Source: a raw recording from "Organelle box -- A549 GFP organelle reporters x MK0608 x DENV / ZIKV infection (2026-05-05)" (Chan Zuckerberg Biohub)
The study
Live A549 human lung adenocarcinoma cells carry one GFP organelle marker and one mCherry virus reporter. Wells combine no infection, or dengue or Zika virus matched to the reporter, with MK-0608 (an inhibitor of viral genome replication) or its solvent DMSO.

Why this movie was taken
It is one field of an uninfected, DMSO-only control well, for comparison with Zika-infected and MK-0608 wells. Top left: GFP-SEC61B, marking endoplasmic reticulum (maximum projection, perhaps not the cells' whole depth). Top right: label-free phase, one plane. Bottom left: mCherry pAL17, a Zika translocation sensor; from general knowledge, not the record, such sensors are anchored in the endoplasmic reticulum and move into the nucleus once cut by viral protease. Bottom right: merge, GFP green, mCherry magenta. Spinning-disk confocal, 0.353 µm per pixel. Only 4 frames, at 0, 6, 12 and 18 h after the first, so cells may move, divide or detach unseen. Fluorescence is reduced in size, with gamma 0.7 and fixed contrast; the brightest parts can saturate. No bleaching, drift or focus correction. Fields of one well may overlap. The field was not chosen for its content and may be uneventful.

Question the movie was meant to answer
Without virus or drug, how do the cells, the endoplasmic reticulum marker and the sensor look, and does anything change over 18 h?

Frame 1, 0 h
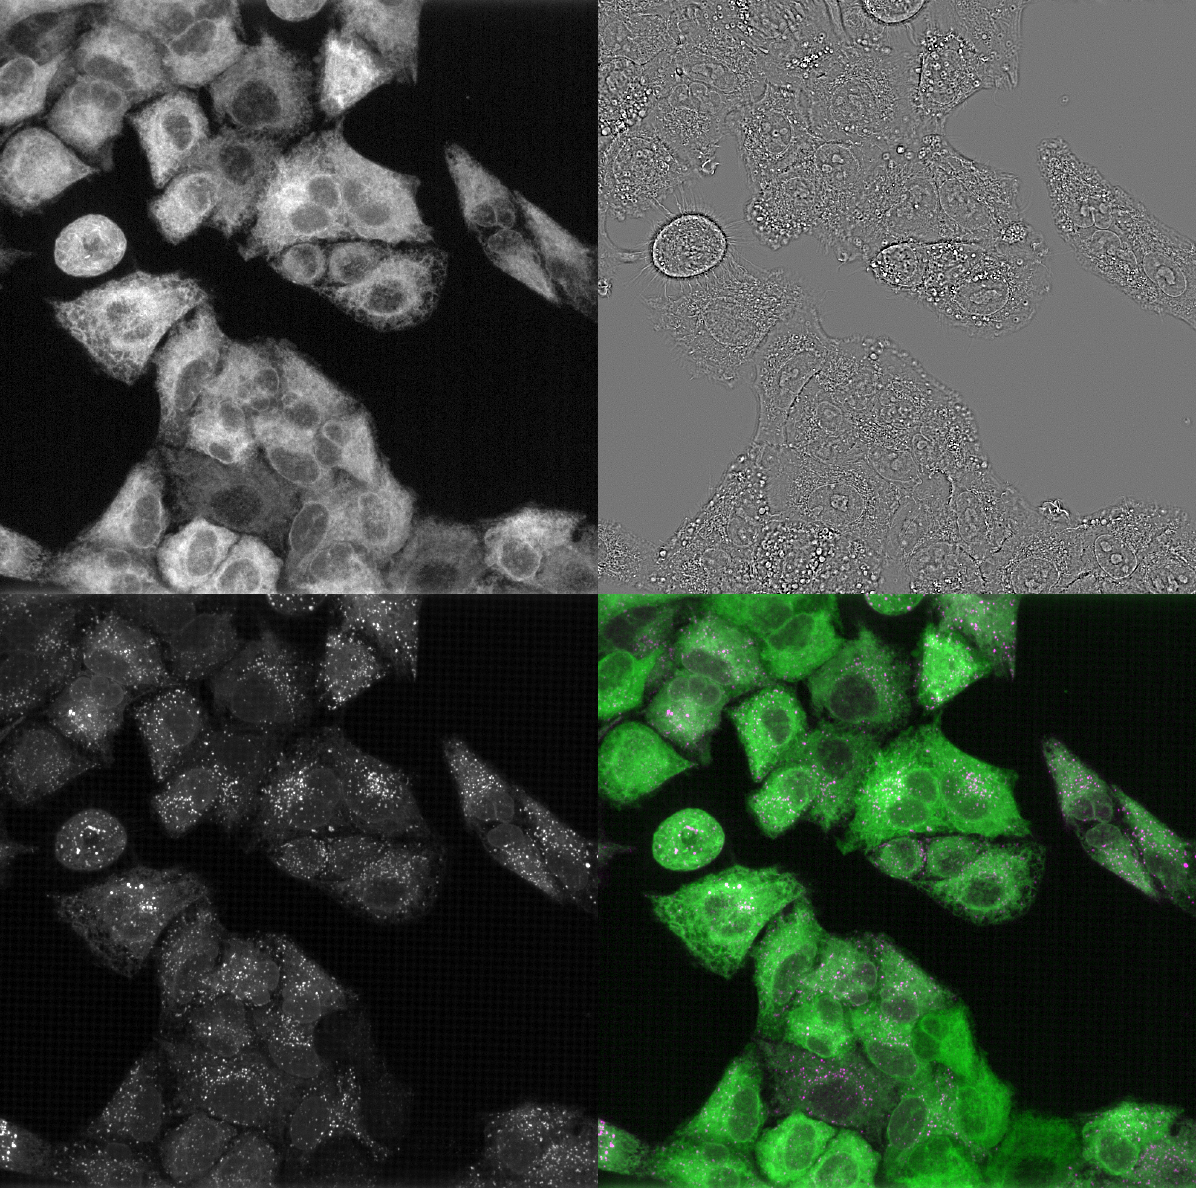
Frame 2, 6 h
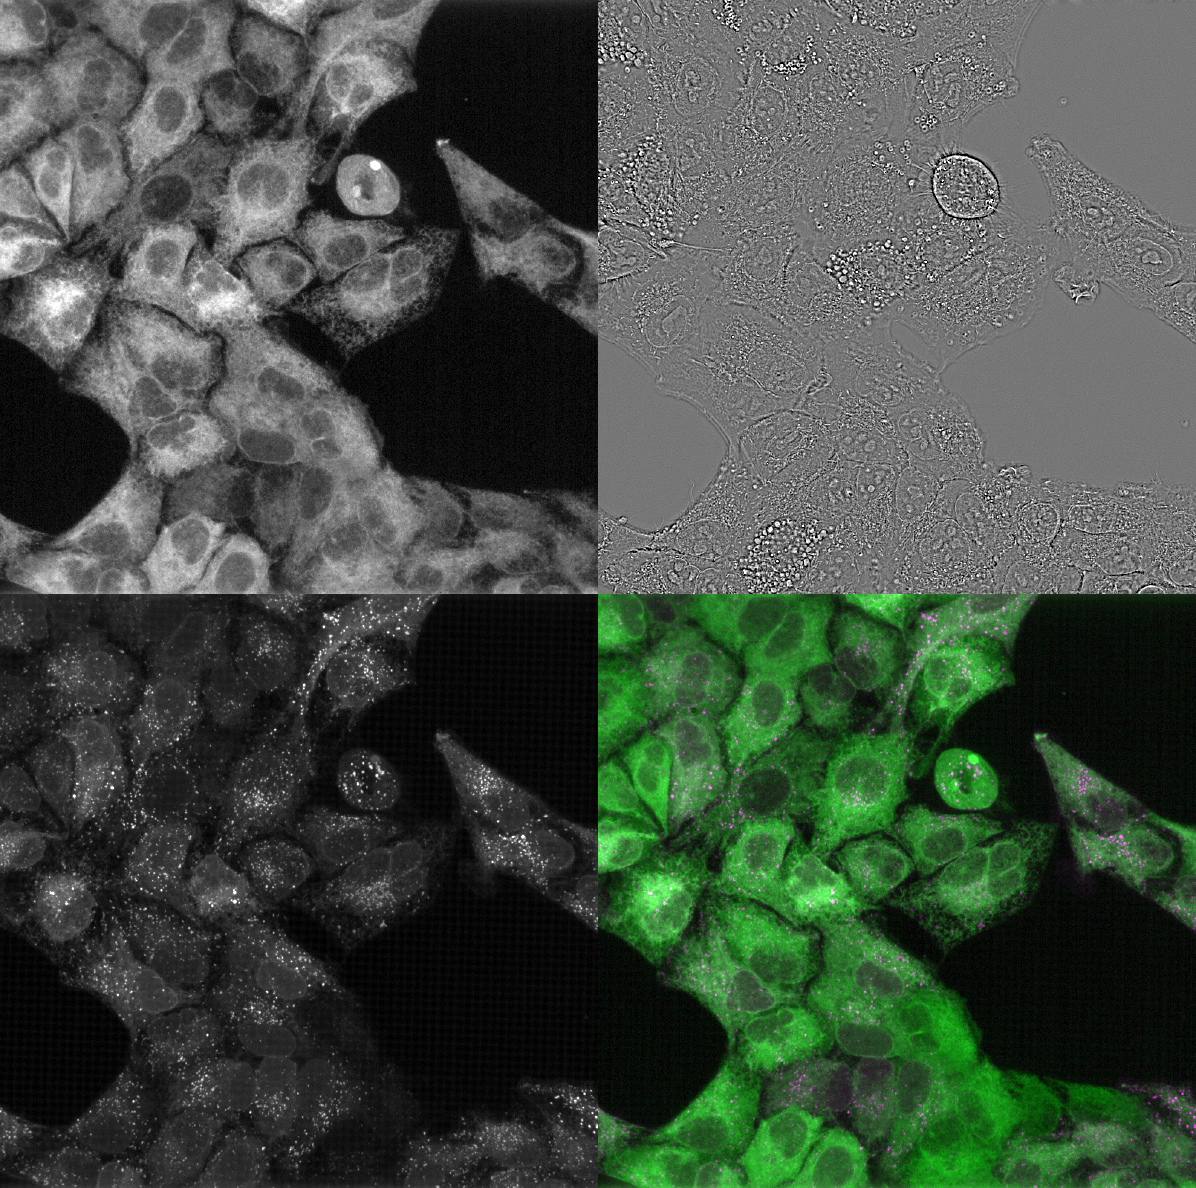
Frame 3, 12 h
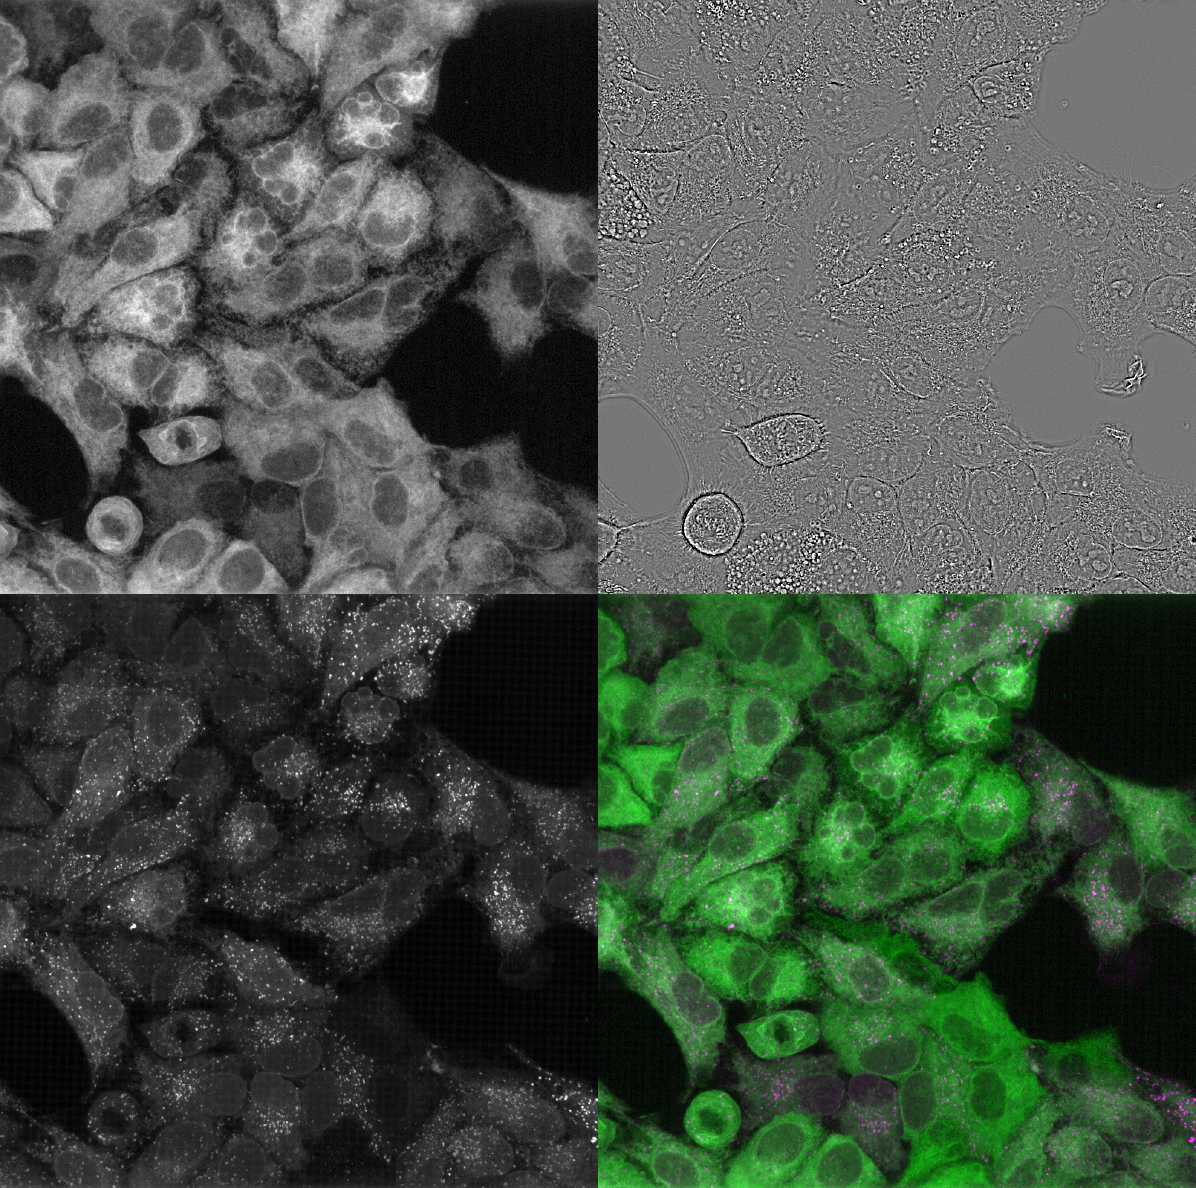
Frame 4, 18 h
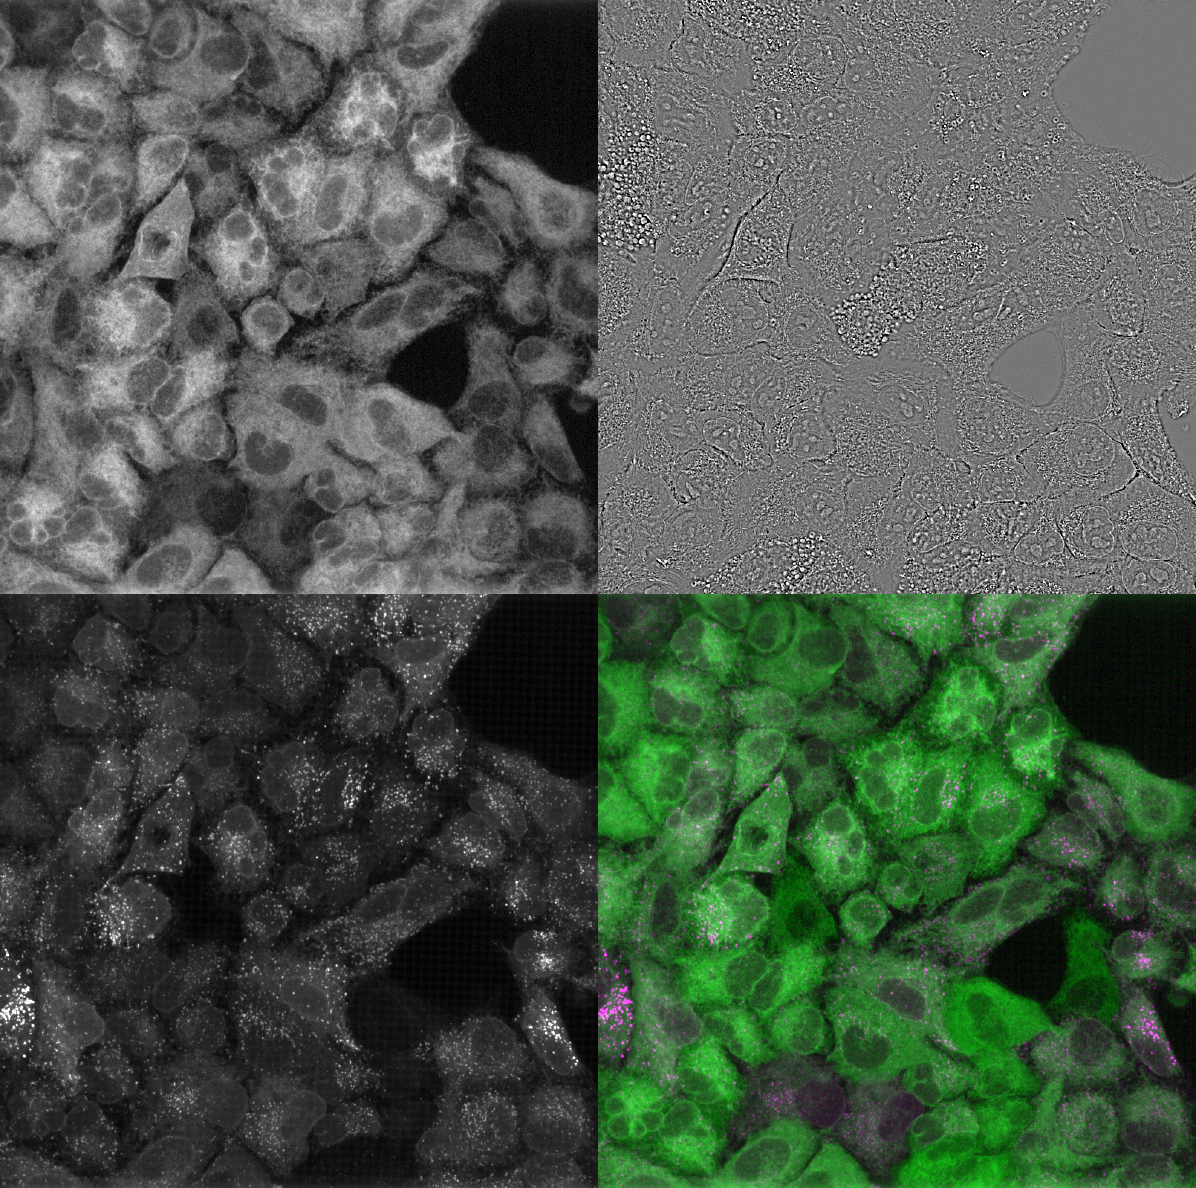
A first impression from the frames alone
Rosettes of small SEC61B-rimmed compartments around a dense ER core become conspicuous in clustered cells without virus. Seen: at 0 and 6 h there are lobed or paired nuclei but no such rosettes. At 12 h several near-neighbours each carry multiple round, envelope-like compartments around an SEC61B-bright centre, and similar cells remain near those places at 18 h. Known: SEC61B labels the nuclear envelope, and missegregation or mitotic slippage gives multilobed or micronucleated nuclei. Inference: the bright core suggests lobes arranged around a common pole where ER collects, such as a centrosome cluster, rather than random fragmentation. Neighbouring cases suggest sister lineages or a local stress. This matters because lobed nuclei could be mistaken for a Zika effect, and the cause (reporter load, light, DMSO, clone instability) is open.

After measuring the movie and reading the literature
Fragmented-looking nuclei in uninfected control lung cancer cells
Without any virus, all five fields examined already had, at the first frame, at least one cell with several small membrane-rimmed bodies that look like pieces of nucleus; faulty cell division is the likeliest cause, but no DNA stain or cell tracking tests it.

The tests that would settle this, DNA, lamin, tubulin and centrosome labels and closely spaced imaging, cannot be run on these movies. What follows is morphology and hand counting.

Seen: four cells at 12 h and five at 18 h in this uninfected field carry three or more small round compartments with SEC61B rims, beside or around bright ER. The sensor channel shows the same outlines. They look like nuclear pieces, but sensor fill exceeds the surroundings in 16 of 20 lobes and in 6 of 10 ordinary nuclei, so that measurement does not identify them.

The claimed absence at the start fails. One main-field cell has such compartments at 0 h, and so do cells in 5 of 5 uninfected fields, from two wells (keys). This partly meets the first reader's own refuting condition. Bright-core rosettes are rarer. In the four DMSO fields they went from 0 at 0 h to 8-9 at 18 h in pass 2, but five were in the main field, which I recognised. In the MK-0608 field they fell from 0-1 to 0 in pass 2 and from 1 to 0 in pass 1. For all multi-compartment cells, counts per covered area did not rise in pass 1 (two fields) but did in pass 2 (three fields without main). My passes differ by up to three cells per frame. A rise with time is therefore unproven.

The core is not shown to be special: median contrast 1.80 in nine rosette measurements against about 1.57 in ten single-nucleus cells, with overlapping ranges. The main GFP view is a maximum projection: it can brighten thick perinuclear ER and flatten lobes at different depths into an apparent ring. It is unlikely to create several complete rims in both channels, but the ring geometry could be partly a projection effect. Resizing, gamma and compression limit intensities. Four frames, six hours apart, hide formation and fate.

Untested inference: mitotic errors in an unstable cancer line leave fragmented nuclei around the ordinary cell centre. Mitotic cells near later rosettes are anecdotal. Light, DMSO, reporter load, sister lineage and a centrosomal pole all remain untested.

Nearest opened paper: PMC9066052, which links ER wrapping of chromosomes to micronuclei using Sec61beta. Left as new is only the occurrence in these five uninfected fields of this reporter line; untreated A549 in PMC6199859 lacked a significant polynucleated fraction. In the one Zika movie opened, multi-compartment counts (1-2/3/3/5) are in the same range, so such nuclei alone should not be read as a Zika effect here.

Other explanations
1) Vacuoles or dilated ER: about 12%. For: round and GFP-dim. Against: by eye, mCherry fill and rim resemble nuclei and phase lacks refractile vacuoles. No DNA test and no known vacuole as reference.
2) Overlap of cells or of lobes at different depths in projection: about 8% for clear rosettes, higher in the crowded E2_8 clusters. Against: by eye, single cell outline around the clear ones.
3) Interphase deformation of one nucleus by microtubules: about 15%; may combine with the leading account. Bean and scalloped nuclei also face a bright patch; microtubule-linked invagination is known after slippage.
4) Light, DMSO or reporter load as a contributor: open, about 25%. Presence at 0 h in 5 of 5 uninfected fields means repeated imaging during the movie is not required; it could still add cases. No untreated or reporter-free control.
5) Crowding or scoring error as the cause of the apparent rise: likely for part, possibly all. Area-normalised pass 1 counts (2 fields) show no rise; pass 2 counts do.
6) Sister lineages explaining neighbours: untested; clustering was not measured against chance.
(1-3 are about the structure; 4-6 can act together with it.)

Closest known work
NEAREST: PMC9066052 (opened). Same: live GFP-Sec61beta, ER-wrapped chromosomes leading to missegregation and micronuclei, with a spontaneous wrapped chromosome in untreated HeLa; its discussion cites multilobed nuclei after ER tethering. Different: DNA-labelled, mainly induced, other cell lines. Left as new here: only that several-lobed, ER-centred forms occur without virus in this A549 reporter line.
PMC13672370 (opened): induced mitotic slippage, deformed nuclei with microtubules at invaginations; RPE-1, BJ, HCT116.
PMC8035210 (opened): multinucleated compartments after CENP-E inhibition in RPE1, predominantly not in DMSO.
PMC6199859 (opened): staurosporine makes A549 polynucleated; untreated cultures lacked a significant fraction.
PMC2464777 (opened): chrysotile-treated HK2 lung carcinoma cells, multinucleated with radial microtubules; rare in controls.
PMC5923373 (abstract only): tumour-derived lines contain giant, often multinucleated cells. PMC10620154 (abstract only): light causes mitotic defects.

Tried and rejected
Against the finding: absence at 0 h (rejected, 5 of 5 uninfected fields); bright core absent at 0 h everywhere (pass 1 counted 1 in E3_14, pass 2 0-1); area-normalised rise (not seen in pass 1); core specificity (overlap); mCherry fill as a nuclear test (not discriminating).
Limits of my measurements: 9 rosette core values come from fewer cells, some measured at both 12 and 18 h. The full 14-value comparison (1.29-2.01, median 1.57) included 4 bright-core, folded or bean-nucleus cells chosen by hand, one perhaps an earlier rosette; the 10-cell subset still overlaps. The 36 px window can include neighbours. No significance test.
Saturation rejected. No automatic count, lineage tracking or total cell count was made. The last literature search could not run.

